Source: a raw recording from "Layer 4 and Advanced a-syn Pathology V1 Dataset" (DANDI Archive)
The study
Alpha-synuclein preformed fibrils, which seed Lewy-like aggregates, were injected into mouse primary visual cortex (V1). Neuronal calcium was then imaged in vivo, in layer 4 (Scnn1a-Cre:GCaMP8s mice, 3-6 months after injection) and at an advanced stage of pathology (Thy1-jRGECO1a mice, 11-13 months).

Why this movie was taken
It is one of many runs collected to follow activity. This is a spontaneous run (spont01) in live Scnn1a-Cre:GCaMP8s mouse 1149, 3 months after injection; the file does not say whether it got fibrils or was a control. GCaMP8s, mainly in layer 4 excitatory neurons, brightens when they fire; it does not label aggregates. Two-photon, one plane. Left: fluorescence, fixed contrast. Right: same field, dF/F against each pixel's 30th percentile in this clip, 0% (black) to +118% (white), so steady brightness does not show there; fine speckle is noise, embossed edges are motion. Raw frames 1120-1719 of 3000 at 10 Hz, averaged in fours: 150 frames, 0.4 s apart, 0-59.6 s, so faster events are blurred. Frames are rigidly aligned and smoothed; bleaching is not corrected. Scale not recorded; the view may be rotated or mirrored.

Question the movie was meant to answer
What spontaneous calcium activity, if any, do the labelled V1 neurons show during this minute, where and when?

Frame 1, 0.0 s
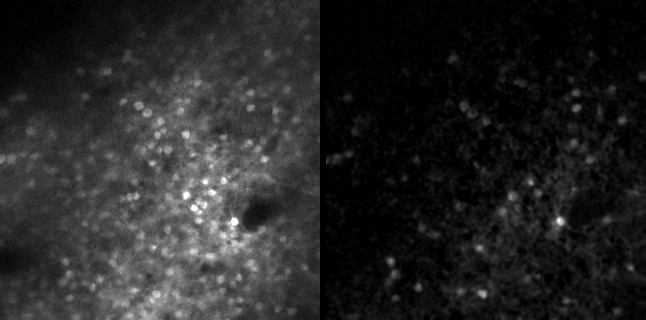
These are excitatory neurons of mouse V1, mostly layer 4 cells that receive thalamic visual input and pass it, through dense recurrent connections, to one another and to the upper layers. When such a cell fires, calcium enters through voltage-gated channels, GCaMP8s binds it and brightens, then dims as pumps and exchangers clear the calcium. The GCaMP8s-filled somata sit in a diffusely fluorescent neuropil of dendrites and axons; the large dark gap is probably a blood vessel, and smaller dark spots may be unlabelled cells or capillaries. With no stimulus specified, the run probes the circuit's internally generated and state-driven firing. Fibril-seeded alpha-synuclein could alter this, but this animal's treatment is unknown and aggregates are unlabelled.

At this moment activity is sparse and uneven. One neuron beside the vessel is far above its own baseline, near the top of the dF/F range, and thin processes around it are faintly raised too, so calcium is probably elevated in its dendrites, consistent with recent spiking. A couple of dozen scattered somata show weaker rises, while many cells bright in raw fluorescence are dark in dF/F: their brightness reflects resting calcium or indicator level. Neuropil is only slightly raised, so there is no sign of a population-wide burst.

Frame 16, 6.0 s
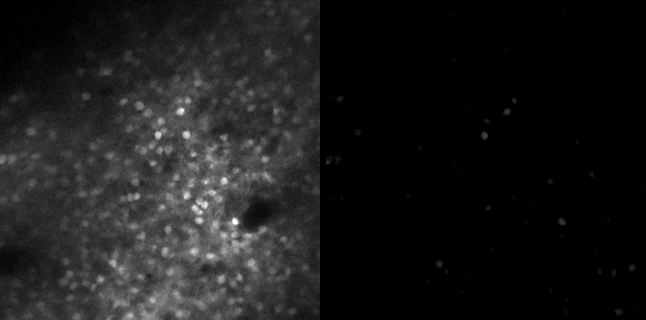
The circuit passes through a brief, shared rise in activity and then falls into a quiet state, while the set of active neurons changes. The neuron beside the vessel peaks by 0.8 s and has dropped to about half by 2.0 s, as expected when firing slows and calcium is cleared. By then the neuropil has risen across much of the field, and a different neuron, farther from the vessel, flares. This suggests many dendrites and axons were active together, probably through shared thalamic or recurrent input, with only a few somata in this plane firing strongly. That neuron has largely faded by 3.2 s but fires again by 4.0-4.4 s, when one nearby joins it and neuropil has briefly recovered.

By 6.0 s the neuropil is at or below baseline nearly everywhere, leaving only a few weakly raised somata. A network lull is the best explanation: neuropil has dropped by about 17% since 5.2 s, while resting somata keep nearly all of their brightness above it, which neither a dimmer image nor a loss of focus would allow. Against this trough, the slight neuropil signal at 0.0 s now looks like moderate ongoing activity rather than rest.

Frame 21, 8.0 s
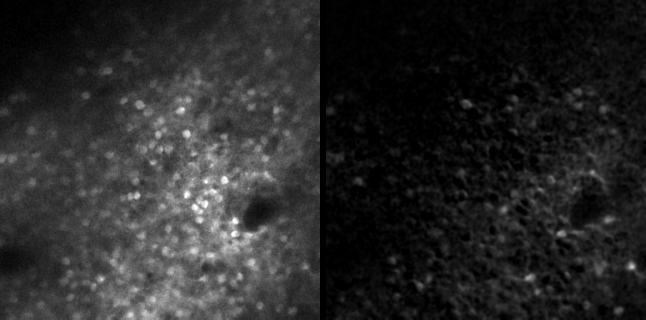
The quiet state persists to 6.8 s, with the few raised somata fading further, and then the circuit re-engages in two stages. Between 6.8 and 7.2 s the neuropil steps up by about 17% across the whole field, from well below baseline to about baseline; it then holds and rises again at 8.0 s, now clearest around the vessel and toward the nearby edge of the field, and weak far from it. An abrupt field-wide recovery followed by a regional gain fits shared input returning to most dendrites and axons and then favouring one territory. A few somata stand out from 7.6 s and brighten further by 8.0 s, two beside the vessel and others farther away, so strong firing is still confined to a minority.

The tissue is moving too: it jumps sideways at about 7.6 s, which embosses cell borders. Resting somata keep their brightness and structure, so this is mainly in-plane movement and most of the gains are probably real activity. Animal movement or arousal could cause both the shift and the activity, but behaviour is not shown here.

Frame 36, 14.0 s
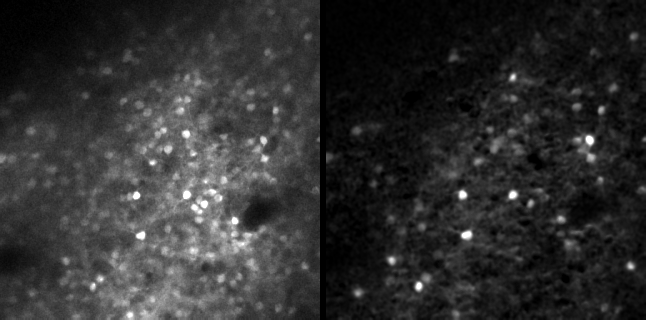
The circuit moves from a brief neuropil rise to a relay of individual neurons, then to a broader activation. The re-engagement suggested at 8.0 s was short-lived: neuropil stays raised around the vessel at 8.8 s, while a distant neuron flares, but falls nearly everywhere by 10.0 s. Even in that trough a neuron near the vessel and another near the far edge of the field fire strongly, so single cells can be driven without field-wide input. The first remains high through 12.0 s, then fades as another, farther away, brightens from 11.2 s and is still high at 14.0 s. GCaMP8s usually decays faster than these multi-second signals, so repeated spiking probably sustains them.

By 14.0 s several more somata are bright and neuropil has risen through the middle, consistent with renewed shared input recruiting a scattered subset. One newly active cell was already visible in raw fluorescence, supporting real calcium entry. The tissue jumps sideways at 13.6-14.0 s, but the vessel outline and resting somata stay as they were, so the other newly bright cells, including the pair beyond the vessel, are also more likely firing than moving into the plane.

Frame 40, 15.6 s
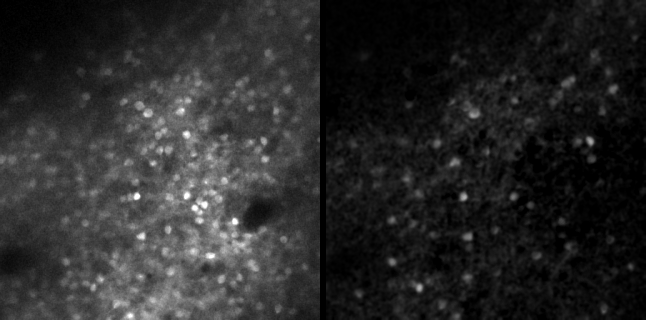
The broad activation crests at 14.4 s and then ends as a shared decay. Neuropil reaches its highest level so far at 14.4 s while the bright somata are still close to their peaks; from 14.8 s these neurons dim together, sample by sample, to roughly half of peak by 15.6 s. Such parallel fading suggests their firing slowed at about the same time, leaving pumps and exchangers to clear calcium while GCaMP8s releases it; taking about a second to halve, it probably also includes some continued spiking. Neuropil falls with them, deepest around the vessel, reaching near baseline there by 15.6 s while a faint signal persists farther away. Shared input has probably withdrawn unevenly, the reverse of the vessel-centred build-up at 8.0 s.

A few other somata rise modestly from 14.8 s, far from the vessel, so the active set is still turning over. The embossing is gone by 14.4 s, yet the pair beyond the vessel remains and fades gradually with the others, making real calcium signals more likely there than a purely focal appearance.

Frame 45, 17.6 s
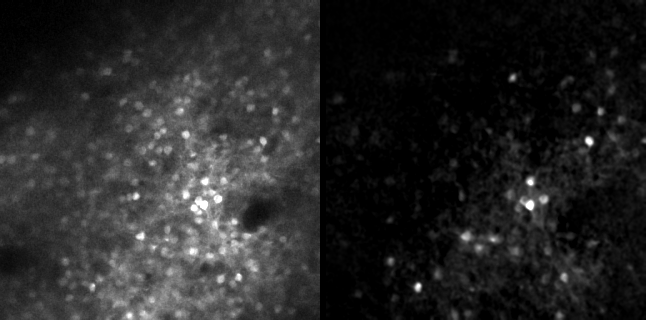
After a short lull, the circuit re-engages locally, with a tight group of neurons near the vessel firing together. Activity keeps falling to 16.4 s, leaving weak somata and near-baseline neuropil. At 16.8 s one neuron in the group begins to rise, as does a more distant cell that was already weakly active. By 17.2 s both are strong and a second group member has flared; by 17.6 s two adjacent cells and a separate trio farther from the vessel have joined.

Neuropil rises around the group while distant regions stay dark, so dendrites and axons there are probably receiving shared local input, amplified by recurrent excitation. The 0.4 s steps are far slower than synaptic delays, so this order does not show cell-to-cell spread.

A small sideways motion at 16.0 s precedes the activity. The soma bordering the vessel that dims then was already fading after 14.0 s, and resting somata keep their brightness, so a focus change is not needed to explain the ensemble; its brightest member was already in view, supporting real calcium entry there.

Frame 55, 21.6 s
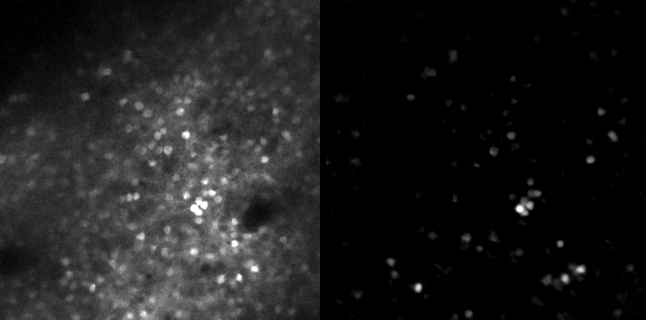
The local ensemble becomes part of a field-wide active period lasting about 3 s, which then ends abruptly. By 18.4 s neuropil signal extends into regions that were dark at 17.6 s, so shared input probably now reaches dendrites and axons across much of the field. Within the group near the vessel, activity broadens and then narrows: the first neuron stays at the top of the display range until about 20.0 s, so its true course there is hidden, and the second fades from 19.6 s, while two neighbours join by 18.8 s and another by 19.6 s. A touching pair is strongest at 20.0-20.8 s. The separate trio weakens after 18.8 s, while two neurons beyond the vessel build up from 17.6 s and another beside it peaks near 20.4 s. Embossing at 18.4-19.6 s marks sideways motion; the resting cells are unchanged, so the turnover is mostly real.

Between 20.8 and 21.6 s neuropil drops to or below baseline everywhere, and most active somata dim but remain visible. This fits a synchronous loss of shared input, with larger somatic calcium loads taking longer to clear than those in thin processes. Resting somata keep their brightness above the neuropil while it falls by about 15%, so an overall brightness or focus change does not explain the drop.

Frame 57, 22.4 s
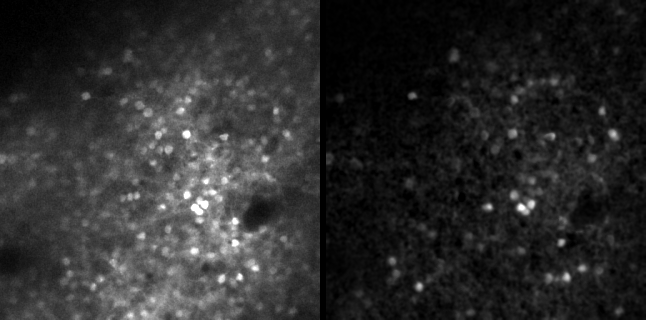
The lull is brief: the circuit begins to re-engage within 0.8 s, so the active period that I described as ending by 21.6 s may only have been interrupted. Neuropil signal starts patchily at 22.0 s, mainly around the middle and near the vessel, and by 22.4 s is modestly raised across much of the field. The vessel lumen itself brightens by about as much as the field, because light from surrounding neuropil spills into it, as in other two-photon work in V1 (PMC5519560), so it cannot serve as a silent reference. Resting somata can: their brightness above the neuropil hardly changes, which argues against a simple brightness or focus change and favours shared input returning to dendrites and axons.

In the group near the vessel, the touching pair stays bright throughout, probably sustained by continued spiking. Several neighbours strengthen again by 22.4 s, one of them clearly, and a neuron just outside the group flares in that sample, as does another farther away. The recovery of many cells at once fits the return of a common drive.

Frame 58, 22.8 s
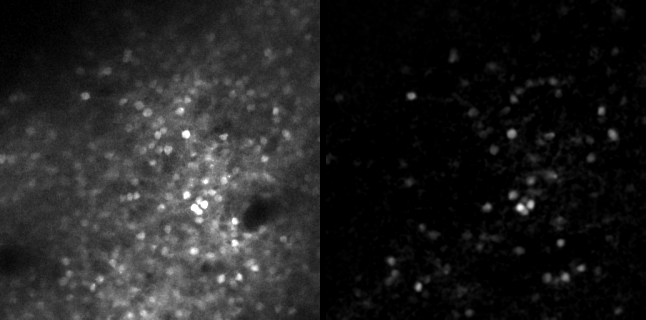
The re-engagement fails almost at once. Within 0.4 s the neuropil falls from modestly raised to at or below baseline across nearly the whole field, leaving only faint patches, mostly near the vessel. Shared input to dendrites and axons has probably dropped away again, so the 22.0-22.4 s rise looks like a short pulse rather than a return to sustained activity. GCaMP8s can decay substantially in this time, and resting somata hold their brightness above the neuropil through the fall, so a calcium drop explains it better than a focus or brightness change. The vessel lumen darkens too, as expected if its light is spill from the neuropil.

The active somata are largely the same cells. The touching pair near the vessel and its neighbour hold most of their signal, whereas the neuron that flared just outside the group, the distant one and those beyond the vessel dim but remain visible. Larger somatic calcium loads, with some continued spiking in the pair, probably explain this persistence. No clear new ensemble is recruited.

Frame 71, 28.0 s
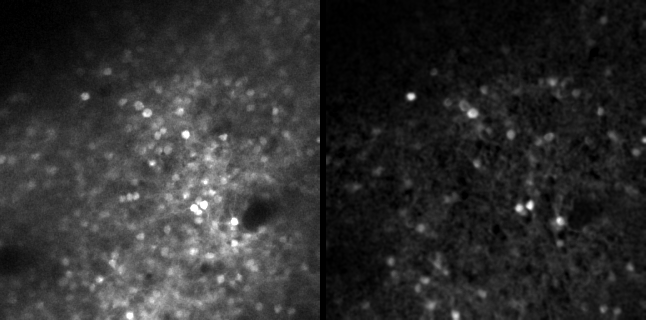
The circuit sinks into a deeper trough and then recovers in steps, with different neurons taking turns. By 23.6 s neuropil is below baseline everywhere and even the group near the vessel has dimmed; resting somata are unchanged, so this is most consistent with a network lull. Neuropil steps back to baseline by 24.4 s and is slightly raised by 24.8 s, then holds a plateau, strongest around and beyond the vessel at 25.6 s, before rising across most of the field at 28.0 s.

A neuron well beyond the group, already weakly active in the lull, peaks around 25.6-26.4 s and fades, while a cell bordering the vessel peaks near 26.0 s. A distant cell brightens and stays high, probably through continued spiking, and another neuron peaks at 27.2 s. By 28.0 s the group has re-brightened in a changed combination: one member of the earlier touching pair fires with the neighbour on its other side, while its former partner fades. A farther cell flares too, and a second neuron bordering the vessel lights up along with a thin process, probably a dendrite, supporting real calcium entry. The field shifts sideways by then, which may affect the neuropil texture.

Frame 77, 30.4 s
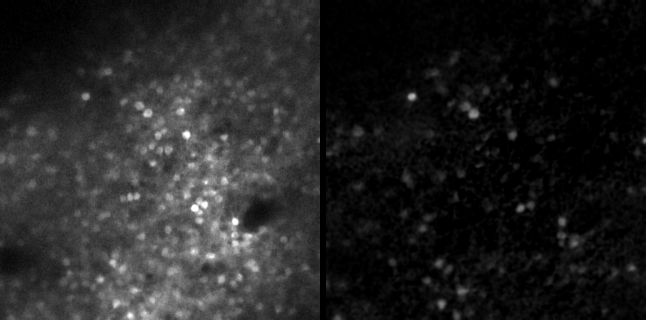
The active period winds down over about 2 s, with neurons dropping out at different times instead of fading together as they did at 14.4-15.6 s. The two re-brightened group members dim from 28.4 s, while the neuron bordering the vessel stays strong until 29.6 s, then drops by 30.0 s. Its thin processes fade by about 29.2 s, before its soma, consistent with faster calcium clearance from small-volume dendrites. Two adjacent cells far from the vessel brighten at 28.8 s and then decline, and one distant neuron remains high throughout, probably through continued spiking.

Neuropil falls first through the middle but briefly strengthens beyond the vessel at 29.2 s, so shared input probably withdraws unevenly. By 30.4 s most neuropil is near baseline, with a faint remnant beyond the vessel.

Embossing from 29.2 s indicates sideways motion. The cells brightening beside the vessel at 30.4 s do so in place, and the resting somata and vessel outline are unchanged, so they are more likely starting to fire than entering the plane, and the lull needs no focus shift to explain it.

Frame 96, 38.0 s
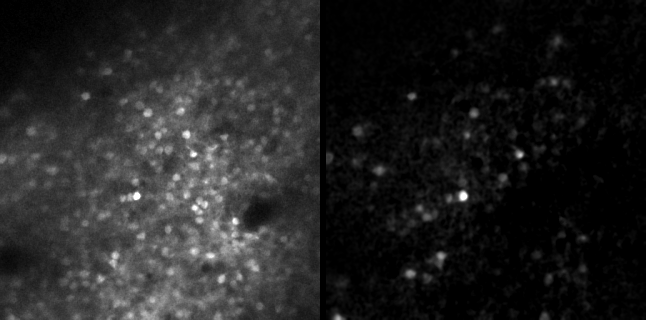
The circuit passes from sparse firing in individual neurons, through its quietest point so far, into a regional re-engagement. Around 31.6 s, during a shallow field-wide lull, a neuron bordering the vessel flares and has faded by 32.8 s, while two neighbours in the middle of the field become strongly active, one with fine branching processes that are probably its dendrites. They persist to 34.4 s, when several scattered somata are raised over near-baseline neuropil; neuropil dips for that one sample and recovers at 34.8 s.

By 35.6 s neuropil is dark everywhere and only a few somata remain; by 36.0 s it is about a quarter below its level at 34 s. Resting somata keep their brightness, so this is most consistent with withdrawn shared input. Neuropil climbs back within 0.8 s, and at 36.8 s it is raised through the middle and away from the vessel but stays dark around it, the reverse of the 8.0 s pattern, so dendrites and axons there probably receive regional input.

Neuropil then partly fades by 38.0 s, yet one neuron reaches the top of the range by 37.6 s: it was active from 32.8 s, had nearly faded at 36.0 s, and has brightened again, probably through renewed spiking. The long-active distant neuron finally declines after 35.2 s.

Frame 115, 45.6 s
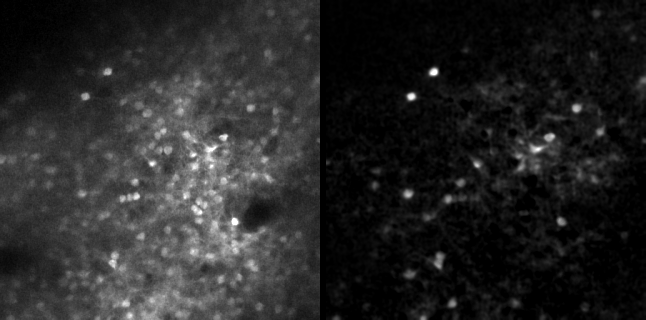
The circuit passes from local firing through a lull as deep as the one at 36 s, then re-engages around a newly active site. At 38.4 s neuropil steps up across the field by about 10%, least around the vessel, and a close neighbour joins the neuron that was at the top of the range at 38.0 s, perhaps because both share the returning input; the two then fade together after 39.6 s. By 41.6-42.8 s neuropil is dark everywhere and most somata are weak, consistent with withdrawn shared input. Resting somata lose about a tenth of their brightness between 41 and 46 s, so a small brightness or focus change may deepen this lull, but the neuropil falls far more. One distant neuron stays bright from 38.8 s through the lull, probably sustained by repeated spiking without strong field-wide drive.

Neuropil returns in steps from 43.2 s. By 45.2 s a second neuron near that distant one has flared, and by 45.6 s, in the middle of the field, a soma and adjacent branching processes light up, probably dendrites filling with calcium. The processes are where a branched cell fired at 32-34 s, which supports renewed firing, although resting somata are dimmest at this point and a slight focus shift may contribute.

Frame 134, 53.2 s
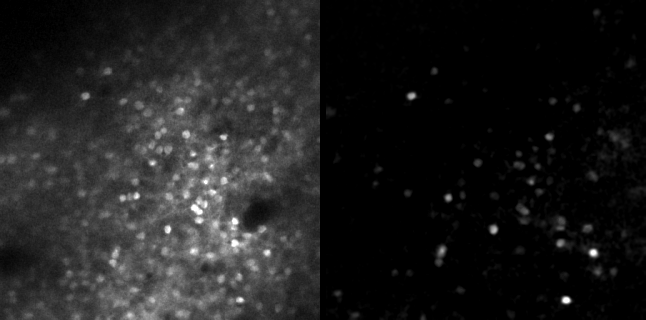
The circuit moves from a locally driven cluster through a strong shared activation into another field-wide trough. The branching processes in the middle dim by 46.8 s, while the adjacent soma peaks at 46.4 s, eases by 47.2 s and climbs again to the top of the range by 50.0 s. Renewed spiking could explain its second rise; the processes may belong to another cell. A close pair far from the vessel and one of two cells in a short row strengthen while neuropil is still near baseline to 48.0 s. At 48.4-48.8 s neuropil then rises by about 13% across the whole field, the second cell of the row flares at once, and more somata are raised than at any other time in this interval, so shared input has probably returned abruptly to an already active circuit. These groups stay strong through 49.6 s. Of the distant two neurons, one fades, with a brief recovery at 48.4 s, while its partner persists.

Neuropil stays modestly raised to 50.8 s, then falls. At 52.0-52.4 s it is at or near baseline over most of the field but raised around and beyond the vessel, where several neurons light up, two strongly; by 53.2 s it is at or below baseline nearly everywhere while those neurons remain bright. Resting somata are unchanged through the motion at 52.0 s, so this is more likely a local activation than a focus shift revealing cells.

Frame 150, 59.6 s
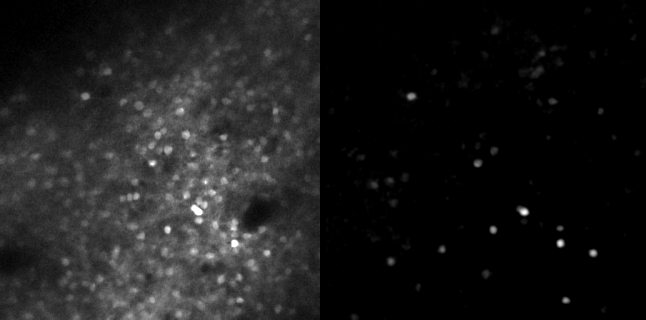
The circuit stays mostly quiet to 56.8 s, interrupted by one short neuropil pulse at 54.8 s, then re-engages weakly and falls silent again. The neurons near and beyond the vessel fade first, leaving few raised somata. At 55.6 s a neuron farther from the vessel flares, and its neighbour follows by 56.4 s, both over neuropil at or below baseline, so again single cells fire without clear field-wide drive. Neuropil recovers to slightly above baseline in places by 57.6-58.4 s, and one member of the earlier touching pair and a cell bordering the vessel peak, both brighter in raw fluorescence too, with faint surrounding processes that are probably dendrites. The rise in shared input is small this time, so local recurrence or specific inputs may matter more in selecting these strong responders.

The two neurons that were brightest at 53.2 s dim by 55.2 s and re-brighten in place by 57.6 s, so renewed spiking now seems more likely for them than a purely focal appearance.

By 59.6 s neuropil is below baseline almost everywhere, lowest around the vessel, while these somata remain visible. Resting somata hold their brightness, so this fits withdrawn input with slower somatic clearance. The minute thus ends as a recurring alternation, with changing but partly reused active cells.

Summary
Layer 4 excitatory neurons in V1 combine thalamic and recurrent input. Firing admits calcium, which GCaMP8s reports until pumps and exchangers clear it. Over this minute, activity alternated irregularly between quiet states and periods when a minority of somata fired strongly over modestly raised neuropil. Neuropil rose around 2 s, 8 s, 14 s, 18-21 s, 22.4 s, 25-29 s, 34 s, 37-40 s, 44-46 s and 48-51 s, and weakly at 55 and 58 s. Troughs came near 6, 21.6, 23.6, 31, 36, 42.5 and 54 s and at the end; some rises were steps completed within 0.4-0.8 s. Most of each rise and fall was field-wide, as expected from neuropil, which in V1 is coherent over at least 200 µm (PMC5519560). Shared input, returning and withdrawing, probably drove this, with recurrence helping select responders.

Active neurons changed continually but were partly reused, and several stayed bright through neuropil lulls, so single cells were not tied to field-wide drive. The group beside the vessel was prominent at 17-23 s; two of its members were bright again at 28 s and a third near 58 s. Motion, clearest around 8, 14, 16, 18-19, 29-30, 38-39 and 52 s, was mainly sideways. Resting somata kept their brightness above the neuropil through most troughs, so these lulls are probably real calcium changes; only around 41-46 s may a small focus or brightness change contribute.

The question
The movie answers this largely. The neurons were clearly spontaneously active throughout: scattered somata, a few small local groups and intermittent neuropil rises, rather than one population-wide burst. At 0.0 s one neuron beside the vessel dominates; at 15.6 s a shared decay has left the active somata at about half of peak; at 22.4 s the group near the vessel fires over raised neuropil; at 38.0 s activity lies mainly away from the vessel; at 48.8 s many somata and field-wide neuropil are active together; at 59.6 s a few somata outlast silent neuropil. Spike counts, sub-0.4 s order and causes are not clear. Field-wide fluctuations of similar size also occur in other runs of this mouse and of two others, so they do not single out this animal. Without treatment identity or aggregate labelling, nothing here can be attributed to alpha-synuclein.

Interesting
1. The group near the vessel was reused in changing combinations: several members together at 18-20 s, a touching pair at 20-21 s, one of that pair with a different neighbour at 28 s, and the other mainly on its own near 58 s. They could share input or be coupled within a recurrent ensemble, though signal spill between touching cells is possible. Confidence is high that partners changed, low for coupling. Separating their signals, testing coactivity against shuffled traces across runs, and stimulating one cell optically would test this.

2. Neuropil activity had a regional part that changed place: greater around the vessel at 8.0 s and 52.4 s, but away from it at 15.6 s and 36.8-38.0 s. This could reflect inputs reaching different retinotopic territories. Confidence is moderate, since resting cells were stable but slight tissue tilt is not fully excluded. Multi-plane imaging with a calcium-independent reference, plus thalamic axon imaging, would separate these.

3. Some somata stayed bright for many seconds while neuropil was low, such as the distant neuron at 38.8-43.2 s. Repeated spiking is likely; slow calcium clearance is possible. Confidence is high for persistence, low for cause. Full-rate deconvolution, cell-attached recording and comparison with known fibril and control animals would help.

